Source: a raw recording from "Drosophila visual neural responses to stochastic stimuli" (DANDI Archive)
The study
The authors image neurons of the motion-detection circuit in the optic lobe of living Drosophila viewing visual stimuli, and manipulate single cell types to ask how the timing of excitatory and inhibitory inputs relates to the speed tuning of the direction-selective T4 (light-edge) and T5 (dark-edge) cells.

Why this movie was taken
It is one of many recordings across genotypes, not chosen for its content, so it may be uneventful. In this female fly, tetanus toxin blocks synaptic output of the amacrine cell CT1, an inhibitory input to T4. T4 and T5 express GCaMP6f (brighter when calcium rises), imaged by two-photon at 930 nm. Left panel: fluorescence, fixed contrast. Right panel: dF/F against each pixel's 25th percentile, -99.3% (black) to +466.4% (white). The clip covers 0 to 59.69 s of a longer session (195 frames, 4 raw frames averaged each, using the stated 13 Hz; the series header says 3 Hz). The stimulus and its timing in this clip are not stored; the scale is not recorded. Frames appear already motion-corrected, so black margins and jumps may occur; 52 raw frames were moved back. Horizontal stripes or uniform flicker are probably stray stimulus light. Orientation may be rotated or mirrored.

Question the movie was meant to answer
With CT1 output blocked, does calcium in T4 and T5 neurons change during the session, and where and when?

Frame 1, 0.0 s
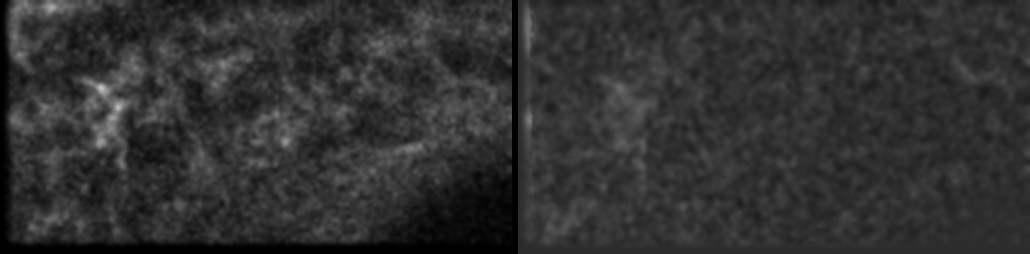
T4 and T5 neurons are the first direction-selective cells in the fly's motion pathway: from other work, T4 dendrites in the medulla read light edges, T5 dendrites in the lobula read dark edges, and both send axons to four direction-specific layers of the lobula plate. Each compares inputs arriving from neighbouring points of the eye, so input timing shapes which direction and speed drive it. CT1, a wide-field GABAergic amacrine cell whose terminals act almost independently in each column (PMC7069908), normally supplies part of T4's inhibition. It also contacts T5 in the lobula, with more synapses than onto T4 (PMC6338461), and it may be T5's main source of local inhibition because T5's columnar inputs are all cholinergic (PMC6917495). Here tetanus toxin, which cleaves synaptobrevin, should stop CT1's vesicle release, while GCaMP6f reports calcium entering T4 and T5. Losing this inhibition could enlarge, prolong or retune the responses of both cell types.

At the start, most of the population is near its resting calcium level: the neuropil shows a mesh of fine processes in raw fluorescence but an almost flat dF/F. One branched cluster of neurites is modestly above baseline, as is a thin curved process on the far side of the neuropil, so a few arbors are probably already active or finishing an earlier response. Intensity along the extreme image border probably reflects motion correction. The unlabelled dark corner probably lies outside the neuropil. T4 and T5 cannot be separated by this shared label, and without stimulus timing I cannot tell evoked from spontaneous activity.

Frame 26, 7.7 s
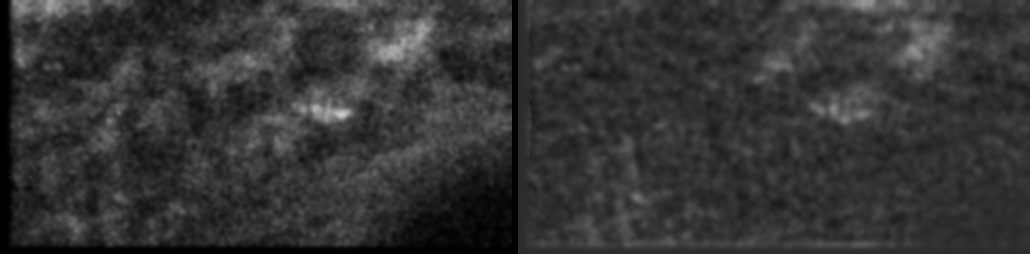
T4 and T5 neurons respond in brief, separate episodes, with partly different arbors taking part each time. By 0.9 to 1.2 s calcium has risen in many fine neurites across the neuropil, and strongly in the curved process, which borders a dark, unlabelled gap. Patches are still raised at 2.5 s, but by 3.7 s the population is back near baseline. At 4.0 to 4.3 s two structures already raised at the start, the curved process and the branched cluster, brighten again while the rest stays quiet. The cluster has faded by 4.9 s, whereas the curved process fades between 5.2 and 5.8 s. Repeated activation of the same sites suggests that particular cells, or small groups, are driven again.

At 7.1 to 7.7 s a few compact clumps become active instead, while the branched cluster is at rest. Because these neurons map the eye point by point, a shift like this could reflect motion crossing different receptive fields, or different directions recruiting different subtypes. The last frame looks smeared, so tissue movement may distort the clumps' shapes. Return to baseline within a second or two shows that blocking CT1 does not leave the neurons continuously active, though without a control I cannot say whether the responses are enlarged.

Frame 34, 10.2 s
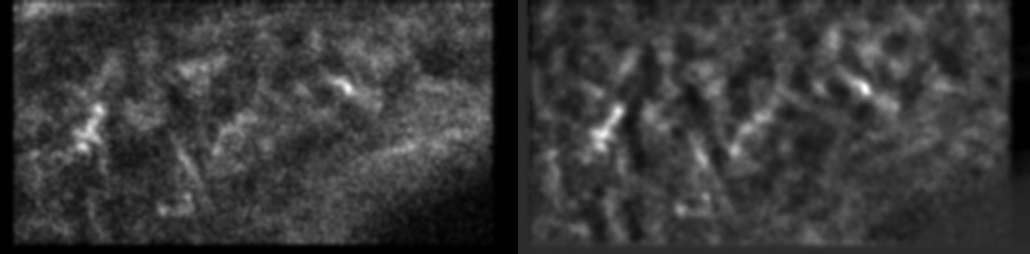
A new episode begins after the last one ends: a small mid-neuropil spot flickers at 8.3 s as the earlier clumps fade, then separate T4/T5 arbors switch on in a staggered order. At 8.9 s a short, beaded neurite on the side away from the unlabelled corner brightens, along with the curved process bordering the dark gap. By 9.2 s a second compact neurite near that gap has joined them, and by 9.5 s the beaded one is dimming while a small hooked process begins to rise. The swellings may be synaptic sites. Such an order would fit motion crossing neighbouring receptive fields, but independent spontaneous events would look similar.

The tissue beside the unlabelled corner also rises diffusely from about 8.9 to 9.2 s, perhaps many fine neurites responding together, although a focus shift could add to it. At 10.2 s the beaded and compact neurites both stand out in raw fluorescence. Their signal stays above rest once the tissue's displacement is allowed for, so calcium is still raised there. The widespread light-dark pairs in dF/F come from that displacement, not from population-wide activation. A general dip at 9.8 s probably reflects blending of mismatched positions.

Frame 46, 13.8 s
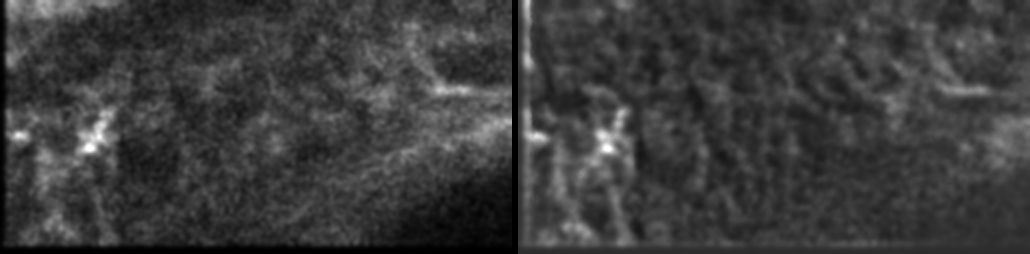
T4/T5 activity peaks, partly subsides, then continues in other arbors while two earlier sites are driven again. The episode still builds to 10.8 s, when the hooked process and fine neurites beside it brighten. The hooked process has faded by 12.0 s, and most of the neuropil is near baseline at 12.6 s. The compact neurite near the dark gap remains partly raised at that moment, so its calcium has not fully cleared between episodes; the beaded neurite is lower, and some of its raw brightness may be resting label.

By 12.9 s a small varicosity at the edge farthest from the unlabelled corner has switched on. On the opposite side the compact neurite, the lower part of the curved process and diffuse tissue near the corner rise with it, becoming stronger by 13.2 s. By 13.8 s the varicosity is still active and the beaded neurite near it has responded again. The compact neurite has dropped back to baseline, but the curved process stays bright. Distant sites starting together would fit a stimulus driving separate receptive fields rather than one sweeping edge, though spontaneous activity remains possible. Another shift against the baseline at 13.8 s makes the fine ripples unreliable.

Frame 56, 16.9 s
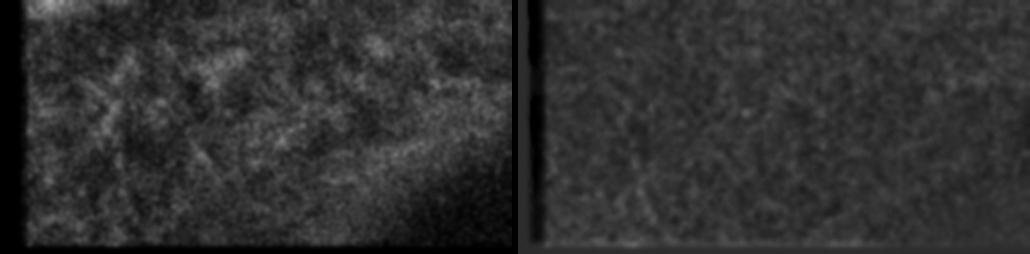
T4/T5 calcium drains from the last set of active arbors, small new sites fire briefly, and the population then comes to rest. The beaded neurite peaks at about 14.2 s and is weaker by 14.5 s, when the varicosity beside it has nearly gone and fine neurites around them stay diffusely raised. The thin process bordering the dark gap is only faint. By 15.1 s little remains, so clearance here takes about a second, a time that combines calcium extrusion with GCaMP6f's own decay.

A patch at the neuropil's border brightens at 15.1 s, followed at 15.4 s by a compact spot beside the dark gap, both visible in raw fluorescence and dF/F. Both are gone by 16.0 s, which would suit a short input to one or a few terminals, evoked or spontaneous. By 16.9 s dF/F is nearly flat while raw fluorescence still shows the resting mesh. Recovery across the neuropil suggests that the remaining inhibition, fading excitation and calcium clearance suffice to end responses without CT1 output.

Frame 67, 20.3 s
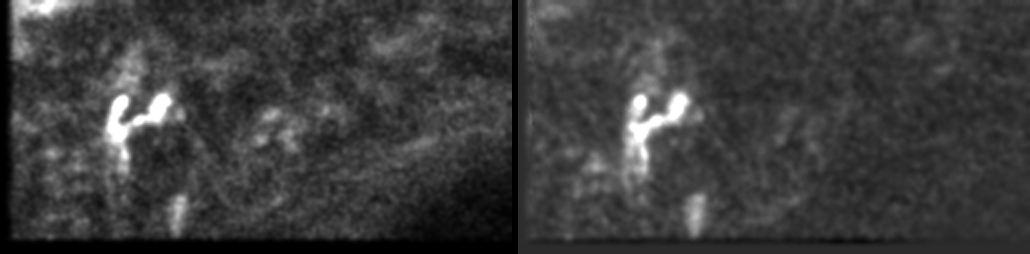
A strong, local T4/T5 response follows the rest period: calcium rises through one branched arbor while most of the neuropil stays quiet. Before it, a small cluster beside the dark gap rises briefly at 17.5 to 17.8 s, and a faint spot near the arbor's fork at 18.2 to 18.5 s could be a weak input, although misalignment ripples make it uncertain; dF/F is almost flat again at 19.1 s. Both branches start together at 19.4 s, and by 19.7 s they and the thin processes below the fork are clearly active. By 20.3 s the fork and branch tips reach the top of the dF/F scale, so their peak cannot be read.

Branches rising together suggest depolarisation spreading through connected neurites and opening voltage-gated calcium channels, although the paired thin processes could belong to more than one cell. The near branch lies where the beaded neurite was active at 9.2 and 14.2 s, so the same neurite may be responding again. A separate short neurite starts later, at about 20.0 s, and is strong by 20.3 s, with a weaker patch beside the arbor. This delay would fit motion reaching a neighbouring receptive field. Activity this confined shows that silencing CT1 does not make the whole population fire together, but its effect on amplitude needs a control.

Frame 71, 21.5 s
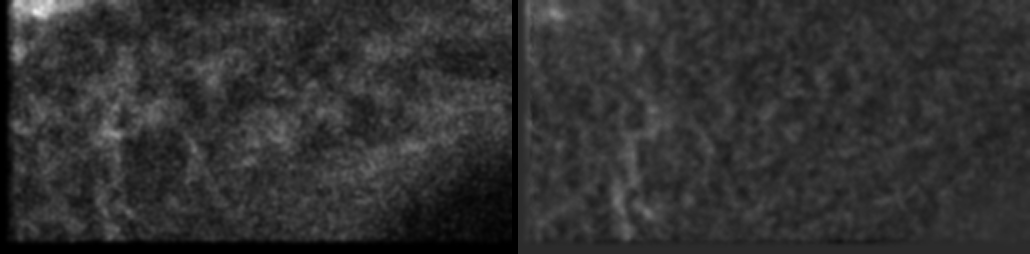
T4/T5 calcium now clears from the strongly active arbor, which goes from the top of the dF/F scale at 20.3 s to only modestly above baseline at 21.5 s. As it dims, a swelling between the fork and the farther branch tip stands out, perhaps a synaptic site or simply a thicker stretch holding more indicator. The separate short neurite, the last to switch on, fades soonest and is nearly gone by 21.2 s, so its input was probably weaker or briefer. A scattered group of small spots farther across the neuropil is clearest at 20.6 s, then fades as well.

Extrusion and buffering of calcium, along with GCaMP6f unbinding, could explain this decline once excitation ends. The branches fall steadily, reaching about half their peak by 20.9 s, and the fork clears last. A tissue shift at 20.6 s thins the arbor's outline, so its shape then is less reliable than its overall decline. Thin processes below the fork stay slightly raised, from slower clearance or weak new input. Even a very strong response therefore ends promptly without CT1 output.

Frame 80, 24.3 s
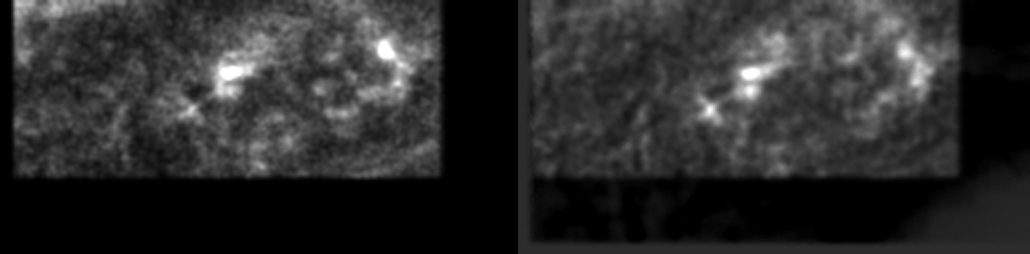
T4/T5 neurons return to rest, then two separated groups of neurites become active just before the tissue moves abruptly. By 22.2 s the thin processes below the fork are back at baseline, so their lingering signal more likely reflected slow clearance than continuing input. The population stays quiet through 23.4 s.

At 23.7 s, while the tissue is still near its usual position, a compact neurite in mid-neuropil and a swelling nearer the unlabelled side are already rising. By 24.3 s a star-shaped process has joined the first, and the swelling continues into a beaded, curved neurite; both groups are bright in raw fluorescence and dF/F. Because the rise begins before the large registration shift, calcium entering distinct arbors is the better explanation, perhaps during motion across separate receptive fields. A focus change accompanying the shift could still exaggerate the later brightness, and 24.0 s appears to blend shifted and unshifted frames, so the steepness of the rise is unreliable. The milder brightening throughout the remaining neuropil fits a focus change as well as diffuse activity.

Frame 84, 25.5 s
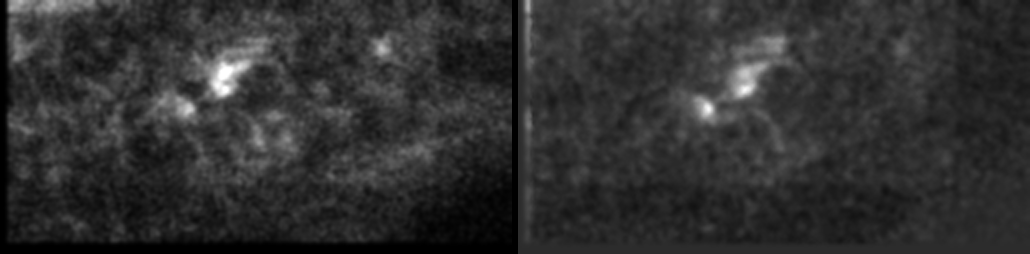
T4/T5 calcium now follows different courses in the two groups of neurites. The mid-neuropil arbor keeps filling: by 24.6 s its activity extends along an elongated process, and it stays bright through 25.2 s while the neighbouring star-shaped process becomes a compact bright swelling. The group nearer the unlabelled side peaks at 24.3 to 24.6 s; its beaded neurite then fades quickly, and its swelling more slowly. A few short neurites beyond the mid-neuropil arbor also brighten at 24.6 s, stay raised through 25.2 s and are weak by 25.5 s.

Because these opposite changes occur while the displacement stays nearly constant, calcium explains them better than a focus change alone. Longer activity in the central arbor probably reflects longer drive, though slower clearance is possible.

At 25.5 s everything dims as the image shifts back, probably blending mismatched frames, so that drop overstates the decay rate. The diffuse brightening disappears with the shift, which favours an imaging cause over population-wide activity.

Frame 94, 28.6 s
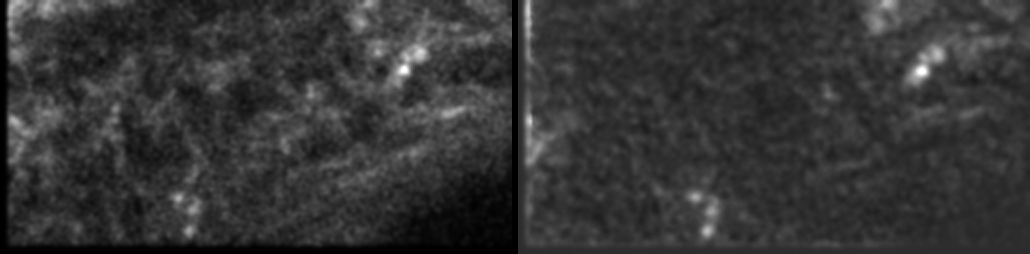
T4/T5 calcium clears from the mid-neuropil arbor, and after a brief rest new, widely separated sites respond. The arbor is still raised at 25.8 s with the tissue back in place, is faint by 26.2 s and level with baseline by 27.1 s. Its dim outline remains in raw fluorescence, so the neurite is still in the plane and has mainly lost calcium, which supports the calcium reading of the earlier brightening.

A small spot at the neuropil's edge farthest from the unlabelled corner appears at 27.1 s, is intense by 27.7 to 28.0 s, and gives way to a weak diffuse patch by 28.6 s. The tissue hardly moves as it rises, so calcium entry is the likely cause, although the spot lies at the limit of the view. At 28.3 s a distant compact neurite and a patch beside it begin to rise; by 28.6 s a chain of varicosities far from them has switched on too, with weaker rises in thin processes near the unlabelled corner. Probably separate receptive fields are being driven, though spontaneous activity is possible. Responses stay sparse and end without CT1 output.

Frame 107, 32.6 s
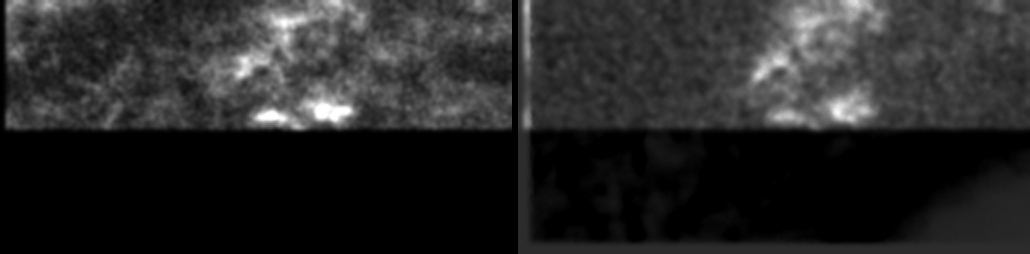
T4/T5 activity passes from one set of neurites to another, nearly stops, and restarts as the tissue shifts. The chain of varicosities is already fading at 29.2 s, while the patch beside the compact neurite becomes intense and a small mid-neuropil process joins it. All weaken by 29.8 s, as a separate spot at the neuropil's edge switches on, peaks near 30.2 s and stays bright to about 31 s. The thin processes beside the unlabelled corner are diffusely raised by then and only faintly so at 32.0 s. This staggered order would fit motion crossing neighbouring receptive fields, or independent events.

By 32.3 s a broad branching region is bright, in a frame that seems to blend two tissue positions, and by 32.6 s two clumps nearby have gone from faint to very bright in raw fluorescence and dF/F. The region and the clumps do not rise together, which favours several arbors filling with calcium, but the same displacement removes half the field and may expose different, brightly labelled neurites. The black region is missing data, not a loss of calcium. Whether these structures fade once the tissue settles will help decide.

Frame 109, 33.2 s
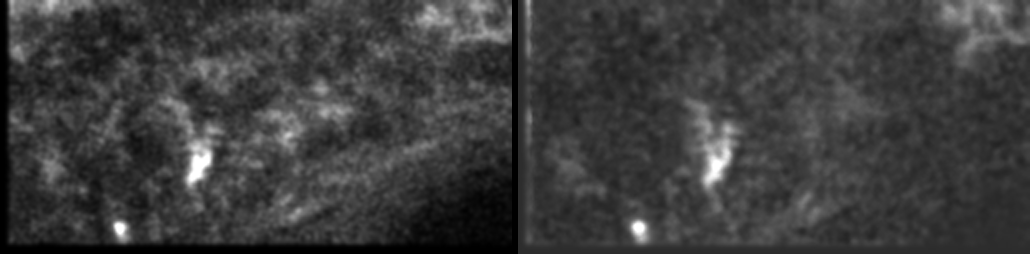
T4/T5 activity moves to other arbors as the tissue returns to place. The broad branching region and both clumps fade by 33.2 s, leaving faint outlines in raw fluorescence at the same positions and little in dF/F. These neurites are therefore still in view and have probably lost calcium, which favours a real response at 32.6 s. However, they dim just as the displacement ends, so a focus change could have inflated their peak and their apparent decay rate.

Meanwhile a forked neurite fills with calcium: its upper branch was in view but quiet at 32.6 s, is raised at 32.9 s, and its stem is intense by 33.2 s. A compact spot at the neuropil's edge is also bright, but missing data hide its onset, and a branching patch on the opposite edge is raised. Most of the neuropil between them stays near baseline. Motion reaching new receptive fields would explain this handover, as would independent spontaneous events; either way, recruitment remains local without CT1 output.

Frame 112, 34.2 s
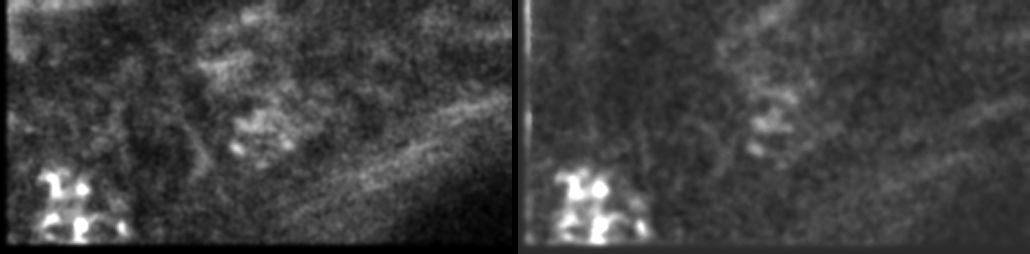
T4/T5 activity now spreads stepwise through a cluster of varicosities at the neuropil's edge. The compact spot there stays intense at 33.5 s. By 33.8 s a neighbouring swelling linked to it by a thin process and a third, weaker one have joined. By 34.2 s calcium saturates dF/F in several swellings farther from the unlabelled corner, while the first spot shrinks and the third fades. Early sites decline as later ones rise, which fits excitation moving across neighbouring receptive fields better than one arbor filling at once; sequential spontaneous events or spread within one arbor remain possible.

Meanwhile calcium leaves the forked neurite steadily between 33.2 and 33.8 s, and the patch on the opposite edge fades. A row of small mid-neuropil sites switches on at 33.8 s, becoming more diffuse by 34.2 s. Landmarks hardly move, so calcium explains these handovers better than displacement. The fibres beside the unlabelled corner begin a slow rise, although their sharper look hints at a slight focus change.

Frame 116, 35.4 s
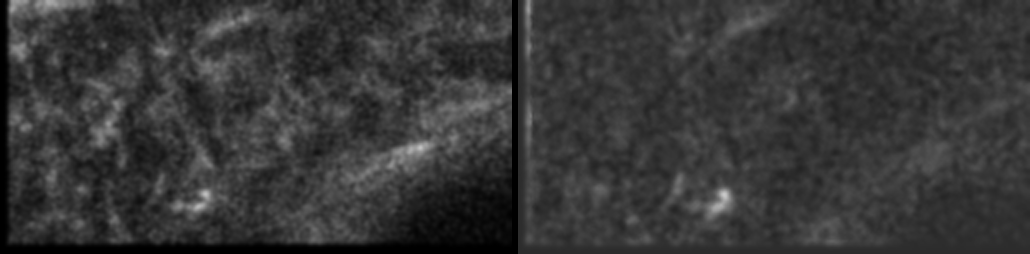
T4/T5 calcium clears from the cluster of varicosities at the neuropil's edge while a smaller neurite nearer the unlabelled corner takes over. The swellings closest to the border drop sharply by 34.5 s, whereas a hooked process and a round swelling stay very bright, the round one through 34.8 s, before nearly vanishing by 35.4 s. Saturation hides when their decline began, but unequal fading suggests that the varicosities differ in peak calcium, drive or clearance, and may belong to more than one cell.

The new neurite, faint at 34.5 s, peaks near 35.1 s with a thin process beside it, then begins to dim. Recruitment thus turns back toward the unlabelled corner, which weakens my single-direction reading at 34.2 s; changing motion or independent events would fit better.

The mid-neuropil sites fade as a streak-like process beyond them peaks around 34.8 to 35.1 s. Even this large response ends within about a second without CT1 output.

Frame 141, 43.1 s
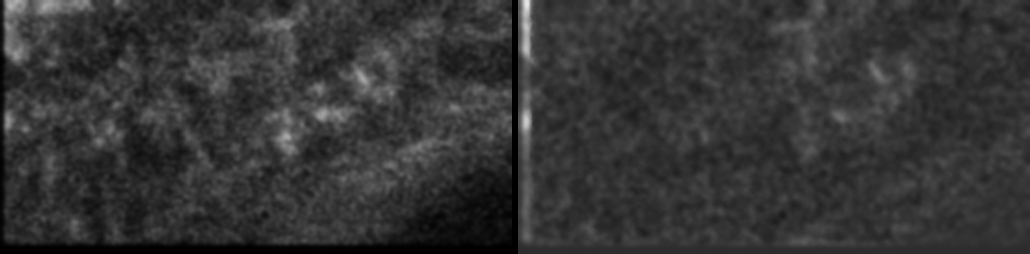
T4/T5 neurons go through two more local episodes separated by near-complete rest. The hooked neurite from the last response is back at baseline by 36.6 s, while a branching patch on the side away from the unlabelled corner is modestly raised. Fibres beside that corner, which began to rise near 33.5 s, stay bright to about 38.8 s and then fade quickly, outlasting most events here. Sustained calcium could explain this, but they also look sharper in raw fluorescence, so a focus change may contribute.

At 38.5 s calcium rises in a forked arbor far from that corner, together with small varicosities around it; it peaks at 38.8 s and is fading by 39.4 s. The tissue hardly moves as it rises. Its fork and branches match those of the arbor that saturated at 20.3 s, so the same neurites are probably responding again. By 40.6 s dF/F is almost flat. Two compact swellings and a thin process then respond from about 41.5 s and peak at 42.2 s, followed by small curved neurites just beyond them at 42.5 s. By 43.1 s all have weakened. This local handover would fit motion reaching adjacent receptive fields, or independent spontaneous events. Quiet intervals still recur without CT1 output.

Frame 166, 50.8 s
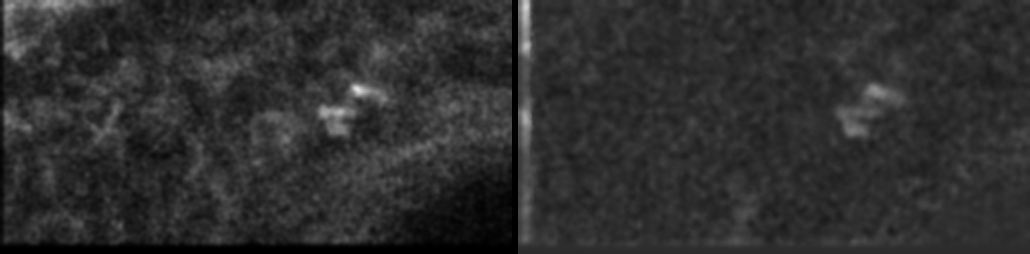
T4/T5 neurons pass through a mostly quiet stretch, then a compact group of neurites responds strongly. By 44.3 s calcium has cleared from the curved neurites, and a short process nearer the neuropil's lower border is active instead, still faintly raised at 45.5 s. At 46.8 s dF/F is almost flat, and by 48.3 s only a faint thin process is detectable. A diffuse patch and a separate branched neurite peak together at 48.9 to 49.2 s and are already fading at 49.5 s, with only a trace left at 50.8 s.

From 50.2 s an elongated neurite and two adjoining swellings brighten in raw fluorescence and dF/F, and they are still bright at 50.8 s. Landmarks hardly move, so calcium entry is the likely cause. The swellings lie at or beside one that peaked at 42.2 s, suggesting that the same terminal or a close neighbour was driven again, perhaps by returning motion, though spontaneous activity is possible. Their surroundings stay quiet, so local recruitment persists without CT1 output.

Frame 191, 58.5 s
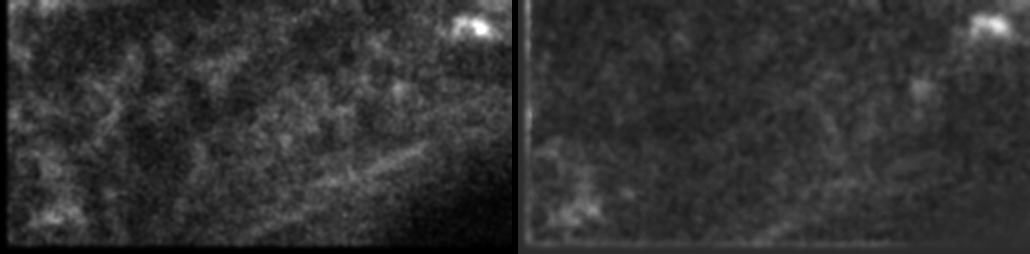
T4/T5 activity passes from the compact group to a longer-lasting response near the unlabelled corner, then stops and restarts at distant sites. By 52.0 s the group is at or near baseline, while a hooked neurite and a straight fibre bordering that corner, both on since about 51.7 s, are bright. A branched mid-neuropil neurite joins them at 52.3 s, and all three are strong at 52.6 to 53.2 s.

By 54.8 s calcium has fallen in the hook and mid-neuropil neurite, but the fibre is still raised and fades only gradually through 56.0 s. The hook stays above half its peak for about 2.5 s, and the fibre for longer, roughly twice or more the duration of most responses here. Continued drive or slower clearance, perhaps in an axon bundle for the fibre, could explain this. The fibre stays visible in raw fluorescence at 57.2 s while dF/F is almost flat, so part of its brightness is resting label.

Activity restarts at 57.5 s in a compact spot, followed at 57.8 s by a thin process leading toward the neuropil's edge and a swelling there. By 58.5 s the swelling is intense, the spot is fading and a diffuse patch on the opposite side is active. This stepwise order would fit motion crossing adjacent receptive fields, or spontaneous events. Activity remains local without CT1 output.

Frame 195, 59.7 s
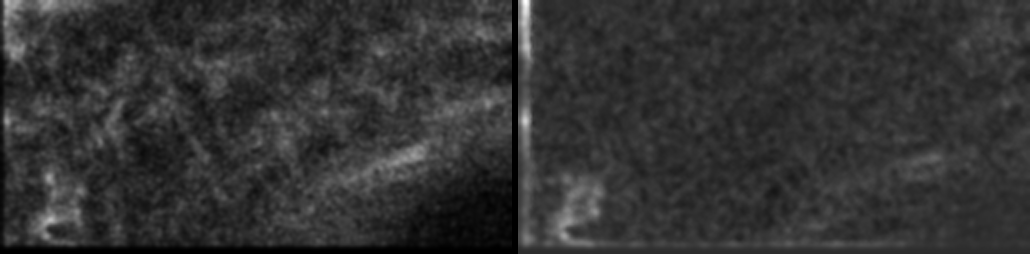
T4/T5 neurons end this clip by dropping one response while sustaining another. Calcium leaves the intense swelling at the neuropil's edge: it is still high at 58.8 s, when a thin process attached to it is also raised, weak by 59.1 s and near baseline by 59.7 s. The weaker spot gains a neighbour at 58.8 s, and both are gone by 59.1 s. On the opposite side, the diffuse patch resolves into a looped neurite that stays moderately active through 59.7 s, its brightest part shifting among swellings. Landmarks hold their places, so continued drive or slower clearance probably explains its persistence, though a slight focus change could contribute. The fibre beside the unlabelled corner is only faintly raised, and sharper focus could account for that.

Over the minute, calcium did change repeatedly, in local, mostly brief episodes at scattered sites with recurring rest. Without CT1 output, these neurons still activate selectively and recover; whether their size or speed tuning changed needs a control and the stimulus timing.

